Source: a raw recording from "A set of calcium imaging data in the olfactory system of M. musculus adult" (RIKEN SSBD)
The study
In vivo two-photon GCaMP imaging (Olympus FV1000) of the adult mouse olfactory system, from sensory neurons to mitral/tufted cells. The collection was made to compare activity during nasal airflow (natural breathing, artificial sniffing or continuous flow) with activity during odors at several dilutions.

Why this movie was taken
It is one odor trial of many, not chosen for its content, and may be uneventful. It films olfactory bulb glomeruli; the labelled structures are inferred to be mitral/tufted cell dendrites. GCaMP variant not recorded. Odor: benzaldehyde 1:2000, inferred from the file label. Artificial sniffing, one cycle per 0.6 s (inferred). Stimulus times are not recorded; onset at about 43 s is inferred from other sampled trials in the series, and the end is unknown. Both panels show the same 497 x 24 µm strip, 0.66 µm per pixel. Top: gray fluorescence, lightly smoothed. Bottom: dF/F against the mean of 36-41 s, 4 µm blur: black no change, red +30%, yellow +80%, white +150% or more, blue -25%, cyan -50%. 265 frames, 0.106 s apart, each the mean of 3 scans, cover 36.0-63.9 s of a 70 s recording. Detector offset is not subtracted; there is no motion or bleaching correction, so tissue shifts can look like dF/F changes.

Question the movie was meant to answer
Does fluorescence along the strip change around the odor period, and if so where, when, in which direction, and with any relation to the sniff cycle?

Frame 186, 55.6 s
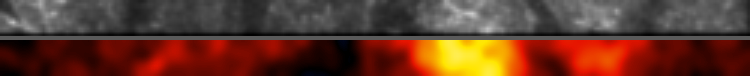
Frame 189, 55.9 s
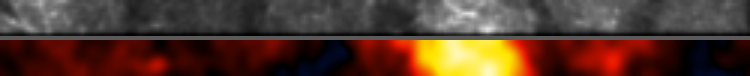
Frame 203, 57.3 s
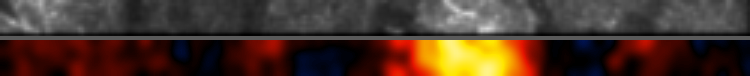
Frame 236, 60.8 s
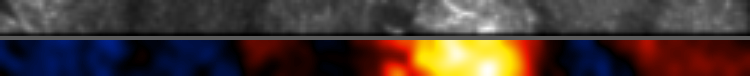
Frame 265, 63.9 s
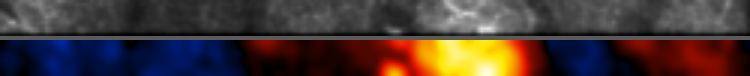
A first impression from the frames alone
A glomerulus with no detectable airflow rhythm before odor follows the sniff after odor. Seen: before odor this tuft had no 0.6 s beat above noise. After the early responders fall silent it swings by about 7-9% per breath on its plateau. Inference: the excited cells may have gained sensitivity to a weak airflow or centrifugal sniff-timed input, or residual odor may be delivered with each breath. Indicator nonlinearity is an important alternative: near a doubled fluorescence, a small unchanged calcium oscillation could become detectable. If the change is neural, brief odor exposure switches the gain of airflow coding in one glomerulus.

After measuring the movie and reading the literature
Breath rhythm in a glomerulus needs no odor
One smell-processing unit in a mouse's brain pulses with each artificial breath after an odor ends, but it pulsed by a similar fraction with no odor in the one companion recording, so the odor was not needed to create the rhythm.

What cannot be tested comes first. There is one odor trial, one late glomerulus and one odor-free companion movie. No repeat, sniff pause or sensory-terminal recording is available, so the cause of any change is untested.

The late glomerulus rises slowly through the odor and stays at about twice its resting fluorescence after the others fall silent. The first reader saw no breathing beat before odor and a 7-9% beat afterwards, and proposed that odor had switched on its sensitivity to airflow.

The later beat is real: 0.062 of resting fluorescence, 2.6% of instantaneous fluorescence, p 1e-5, with one phase in 6 of 6 sub-bands. Measured movement is too small to make it. Before odor the same measure is about 0.0065, borderline but with some consistent phase. Within this trial the contrast is large and remains unexplained in part.

The conclusion does not follow. In 1 of 1 companion movie without odor, the same glomerulus beats by 2.7% of its fluorescence before the airflow step and 2.4% late. Odor is therefore not needed for its rhythm. In the odor trial the beat was already present at odor onset, when fluorescence was 1.4 times baseline, peaked near the inferred odor end, and then fell while fluorescence rose. Ordinary sniff coupling plus odor-timed drive, seen through an indicator of unknown curve, is the most economical account.

Several measurements speak against a simple version of it. The odor trial's pre-odor beat is only a quarter of the companion's. The plateau beat leads the odor-free timing by about 50 degrees (CI 24 to 76), in the direction opposite to that expected from slowed calcium decay. Increased airflow in the companion made this glomerulus's beat smaller, not larger. A weak beat in the companion's dark gap, and its 1.4-1.5x brighter gray panel, make the comparison across movies less secure than one within a movie.

The plateau timing is close to that during odor (difference -13, CI -35 to 9). Two of the three other responders, B and M, are back within error of their own pre-odor timing, and the third, A, has no detectable plateau rhythm. This could be odor lingering at one receptor or, less probably, a brief circuit memory. It weakens with time: in the second half of the plateau the phase no longer differs detectably from the odor-free one (+31, CI -12 to 67), although the two halves do not differ significantly either.

Sniff locking without odor is established, most closely in PMC7378796, with airflow responses in many glomeruli cited in PMC13116878. The probable source paper could not be read. What is left as possibly new is a single early-plateau phase in one trial, which repeated trials with a pause in sniffing would settle.

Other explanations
1. Residual odor or slow unbinding at T's own sensory neurons (about 40% as a contributor, overlapping with the main explanation). For: plateau phase near odor phase, and the drift of the second half towards airflow phase is in the expected direction (difference 27, CI -17 to 79, not significant). Against: 3 of 3 other strong or moderate responders lose the odor rhythm. A has no detectable plateau beat (Rayleigh p 0.46), B falls 0.160 to 0.014, M 0.073 to 0.015, and B and M are back within error of their pre-odor phases. The residue must be receptor-specific.

2. Odor-induced neural gain for airflow (first reader; about 15%). For: 9-fold rise within 1 of 1 odor trial. Against: similar fractional beat without odor, phase lead over airflow, beat already large at odor onset, indicator not corrected. Not excluded.

3. Indicator nonlinearity alone (about 15%). For: gain could be several-fold. Against: phase lead; beat falls as F rises.

4. Centrifugal or intrabulbar rhythmic inhibition (about 10%): untestable here. T's rhythm in b is anticorrelated with L and A (-0.7), which fits either inhibition or a different airflow phase.

5. Movement or contamination (under 5%). Against: checks. For: the weak gap beat in b pre and T phase within error of M's there.

6. Noise (under 3%). Against: spectral peak at 1.67 Hz, p 1e-5. Slower fluctuations reach about 0.045-0.05.

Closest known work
Nearest: PMC7378796 (opened at keyword passages). Baseline sniff-locking of sensory terminals and of mitral and tufted cells, in calcium and voltage. Same: odor-free rhythm with cell-dependent phase. Differs: no before/after comparison around a persistent odor response in the passages seen.

PMC13116878 (opened at passages): cites airflow responses in about 50% of glomeruli at sensory axons and 80% at mitral dendrites. Same: airflow activity without odor. Differs: studies a basal map.

PMC3027679 (opened at passages): rat; deodorized airflow gives a slow LFP rhythm, not changed by flow rate. Differs: LFP and units.

PMC3610170 (opened at passages): sniff-driven MTC calcium modelled as summed sniff responses. Differs: natural sniffing, no rhythm change in a single glomerulus after odor seen.

PMC5719977 and PMC4219419: opened by keyword, nothing relevant returned. PMC4585128: abstract only, habituation after prolonged odor.

Left as possibly new: only the early-plateau phase resembling the odor phase, in 1 glomerulus and 1 trial.

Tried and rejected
- Movement: registration finds a beat up to 0.07 px, with negligible predicted effect on T (a check failed on a library argument).
- Global brightness: rejected by the silent gap on the plateau and different neighbour phases.
- Slow indicator kinetics as cause of the phase shift: my first draft allowed this; the sign check shows a lead, so it is now counted as unlikely, though not modelled.
- Stable phase memory through the plateau: not upheld; the second half is indistinguishable from odor-free phase.
- Indicator curve: output depends on assumed parameters, so it decides nothing.
- Averaging and display: each frame is the mean of 3 scans (0.106 s), about 5.7 frames per cycle, enough to sample the beat. Averaging lowers its amplitude slightly and equally in all windows. Gamma, black level and smoothing change percentages but cannot create a rhythm or phase. The excerpt ends at 63.9 s, so the end of the plateau is not seen. Movie b is 1.4-1.5x brighter in the gray panel, either by display scaling or acquisition, so amplitudes across movies are less secure than those within one.
- Searches for post-odor phase retention found nothing matching.

